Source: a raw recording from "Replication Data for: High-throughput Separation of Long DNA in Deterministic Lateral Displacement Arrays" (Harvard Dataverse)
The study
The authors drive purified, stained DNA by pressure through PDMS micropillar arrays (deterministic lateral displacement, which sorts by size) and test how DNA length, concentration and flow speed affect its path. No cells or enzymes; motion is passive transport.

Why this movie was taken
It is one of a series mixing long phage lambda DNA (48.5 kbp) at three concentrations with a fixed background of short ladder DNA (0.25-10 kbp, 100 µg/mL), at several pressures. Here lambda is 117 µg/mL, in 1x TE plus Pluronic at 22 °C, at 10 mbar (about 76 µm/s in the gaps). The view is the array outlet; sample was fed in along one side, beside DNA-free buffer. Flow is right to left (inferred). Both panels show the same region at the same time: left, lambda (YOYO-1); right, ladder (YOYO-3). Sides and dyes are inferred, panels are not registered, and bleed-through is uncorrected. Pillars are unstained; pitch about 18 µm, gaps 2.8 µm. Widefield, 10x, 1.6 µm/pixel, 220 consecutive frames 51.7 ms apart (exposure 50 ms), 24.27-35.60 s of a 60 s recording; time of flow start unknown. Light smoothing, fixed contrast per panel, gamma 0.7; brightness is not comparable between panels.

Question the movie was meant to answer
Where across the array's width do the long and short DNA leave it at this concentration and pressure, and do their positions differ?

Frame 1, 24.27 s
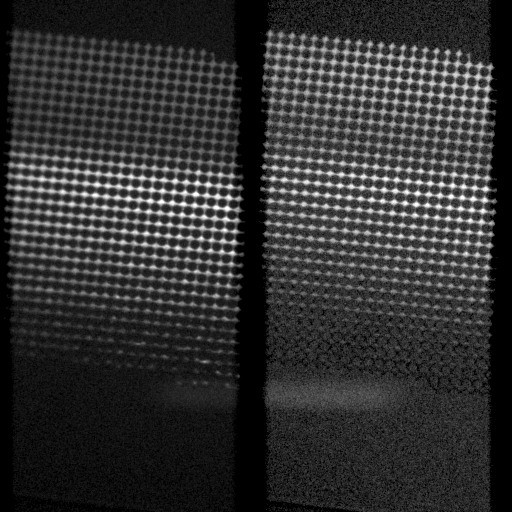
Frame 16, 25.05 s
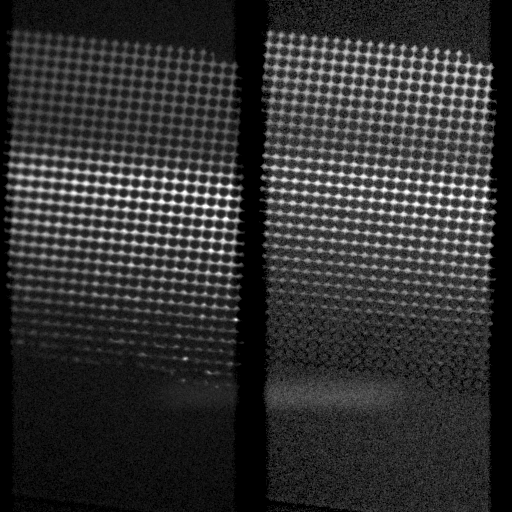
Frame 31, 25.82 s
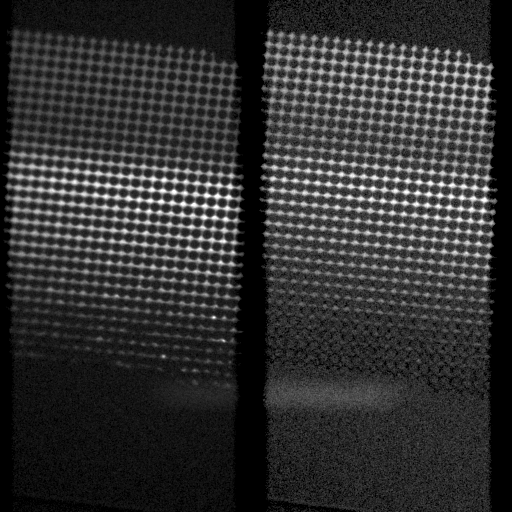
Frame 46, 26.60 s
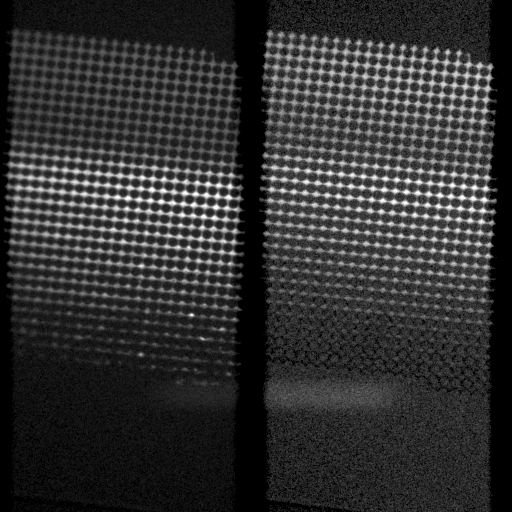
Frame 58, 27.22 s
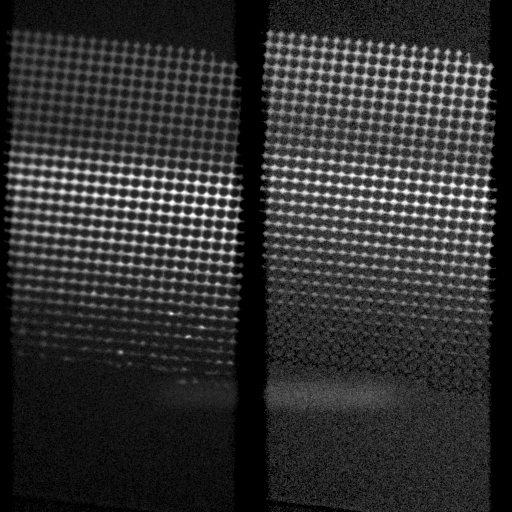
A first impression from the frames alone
Short ladder DNA has a second maximum that begins where the lambda band begins. Seen: ladder is strong at the array edge, weakens inward, then brightens again in the rows where lambda becomes dense, and this holds throughout. Established: passive sorting of a broad length mixture by size alone has no reason to place a ladder step at lambda's front. Earlier measurements in the notes: ladder-to-lambda ratio in bright objects varies from about 6% to 25%, so constant bleed-through can supply only a small part of the peak. The notes also say the peak is absent at low lambda concentration (at 50 mbar) and at 1000 mbar. Inference: near overlap concentration, lambda may carry or entrain short DNA, which would spoil sorting by size. Displaced long ladder or dye exchange are alternatives.

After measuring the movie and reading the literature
Short DNA shows second stream under long DNA
In one recording of a pillar array meant to sort DNA by length, the short-DNA colour forms a second, steady stream exactly where the concentrated long DNA begins, more than simple colour leakage explains; whether this is short DNA carried along, as the authors already suggest, or dye that changed molecules is untested.

What cannot be tested comes first: no recording of ladder alone, lambda alone or swapped dyes was available, and no other movie repeats this condition. The cause is therefore inferred.

The array should leave short DNA along the feeding side and push long DNA across. Here the ladder channel is bright at the edge, fades, then brightens again where lambda becomes dense. This is real: the second peak exceeds valley and edge in 220 of 220 frames, also in single unprocessed display frames, and its half-rise matches lambda's within about one pixel in three of three time thirds. It is one movie.

The obvious worry is lambda's dye leaking into the ladder channel. Lambda objects drift through, and anything that leaks from them, or sticks to them in fixed proportion, must flicker in both panels. The flicker gives 0.11-0.25 per unit of lambda in front, band and tail, for dim and bright objects alike. A planted leak of 0.6 was read as about 0.5, so a large leak would have shown. The static ratio is about 0.85 in the band and 0.23-0.44 in the far tail. Leak explains about 25-29% of the rise at the central value and at most 57%; a peak 1.75-2 times the valley remains.

The other movies help little. None of four shows a separate second peak, but a planted lambda-shaped signal was detected in only one, dilute lambda at 50 mbar, so only that absence counts, and it differs in pressure too. In the two other concentrated movies the ladder follows lambda broadly, yet flicker and static ratio are close there, so leak, shared dye and carried DNA cannot be separated.

The best reading is that short DNA is carried with the crowded lambda stream (about 55%). Against it, individual lambda objects show no extra ladder signal, so carrying is not seen directly. Dye moving from ladder to lambda is the main rival (about 27%): the band ratio is nearly constant and the left panel shows signal in ladder-only rows. It struggles with the low ratio of tail and flickering lambda, but a smooth, non-flickering majority is not sampled. Long ladder fragments and a slow transient are less likely, and not excluded.

The source paper (PMC9611613, opened) already reports that at high lambda concentration the samples travel together and that lambda 'might be carrying the shorter fragments'; Figure 2B should plot this curve. What is left is the split shape, its registration to the lambda front and a limit on leakage, from one movie.

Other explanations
1) Dye transfer from ladder to lambda, about 0.27. For: constant band ratio; left-panel signal in ladder-only rows (could be YOYO-1 on ladder, or lambda fragments); YOYO staining is heterogeneous and equilibrates slowly (PMC3799460). Against: tail lambda and flickering lambda, dim as well as bright, lack that ratio. Not excluded, because a smooth majority of lambda that does not flicker is not sampled.
2) Longest ladder fragments (8-10 kbp) displaced by size, about 0.08. For: coil size near the critical diameter (inference) and gentlest flow. Against: 58-67% of leak-corrected signal lies in or beyond the lambda front, more than two of 14 ladder lengths are likely to hold (inference; mass shares not checked), and the position would match lambda's front by accident. The dilute movie has no such hump, but at 50 mbar.
3) Transient left from an earlier pressure, about 0.07: steady for 11 s, while transit of a 23 mm array at these speeds takes minutes. Not testable here.
4) Constant optical leak as the whole cause, about 0.03: would need about 0.7; measured 0.11-0.25, tail ceiling 0.34. As a minor part it is likely.
Averaging, gamma, drift and saturation: excluded for the peak's existence. The 11 s excerpt could hide slow change.

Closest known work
Nearest, opened: PMC9611613 (source). Same data, same co-displacement claim, same proposed mechanism; it speaks of 'broadening' and 'similar trajectories'. Left as new: the split shape, its alignment to lambda's front, and a limit on colour leakage, from 1 movie. 
PMC10603618 (passages opened): same group, DNA waves in pillar arrays that can raise or lower separation quality; nothing on short DNA carried by long in the passages returned. 
PMC3799460 (passages opened): slow, heterogeneous YOYO staining, relevant to the dye rival. 
PMC10893274 and PMC5827740 (only openings shown in search, not opened): DNA waves in two array geometries; viscoelastic media shift DLD critical size by about 40%. 
PMC312029 (cited by the source, DNA concentration in pulsed-field gels): could not be opened.

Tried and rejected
Row-mean ratios in the far tail depend on the background chosen (0.057 or 0.069), so pillar-lattice contrast was used. The instrument-variable slope blew up in rows without lambda objects. Comparing left-panel ladder signal between movies was rejected because contrast differs. Band speed (about -1.25 px/frame) against edge (about -1.4) is at the method's resolution. Mean-image registration is ambiguous because pillars repeat; moving objects gave about (3, 255) px. Ladder-only fluctuation slopes (0.05-0.57, r mostly 0.3 or less) were not interpreted. The second-peak detector is blind in 3 of 4 other movies (planted signal not found), so their negatives were dropped as evidence.

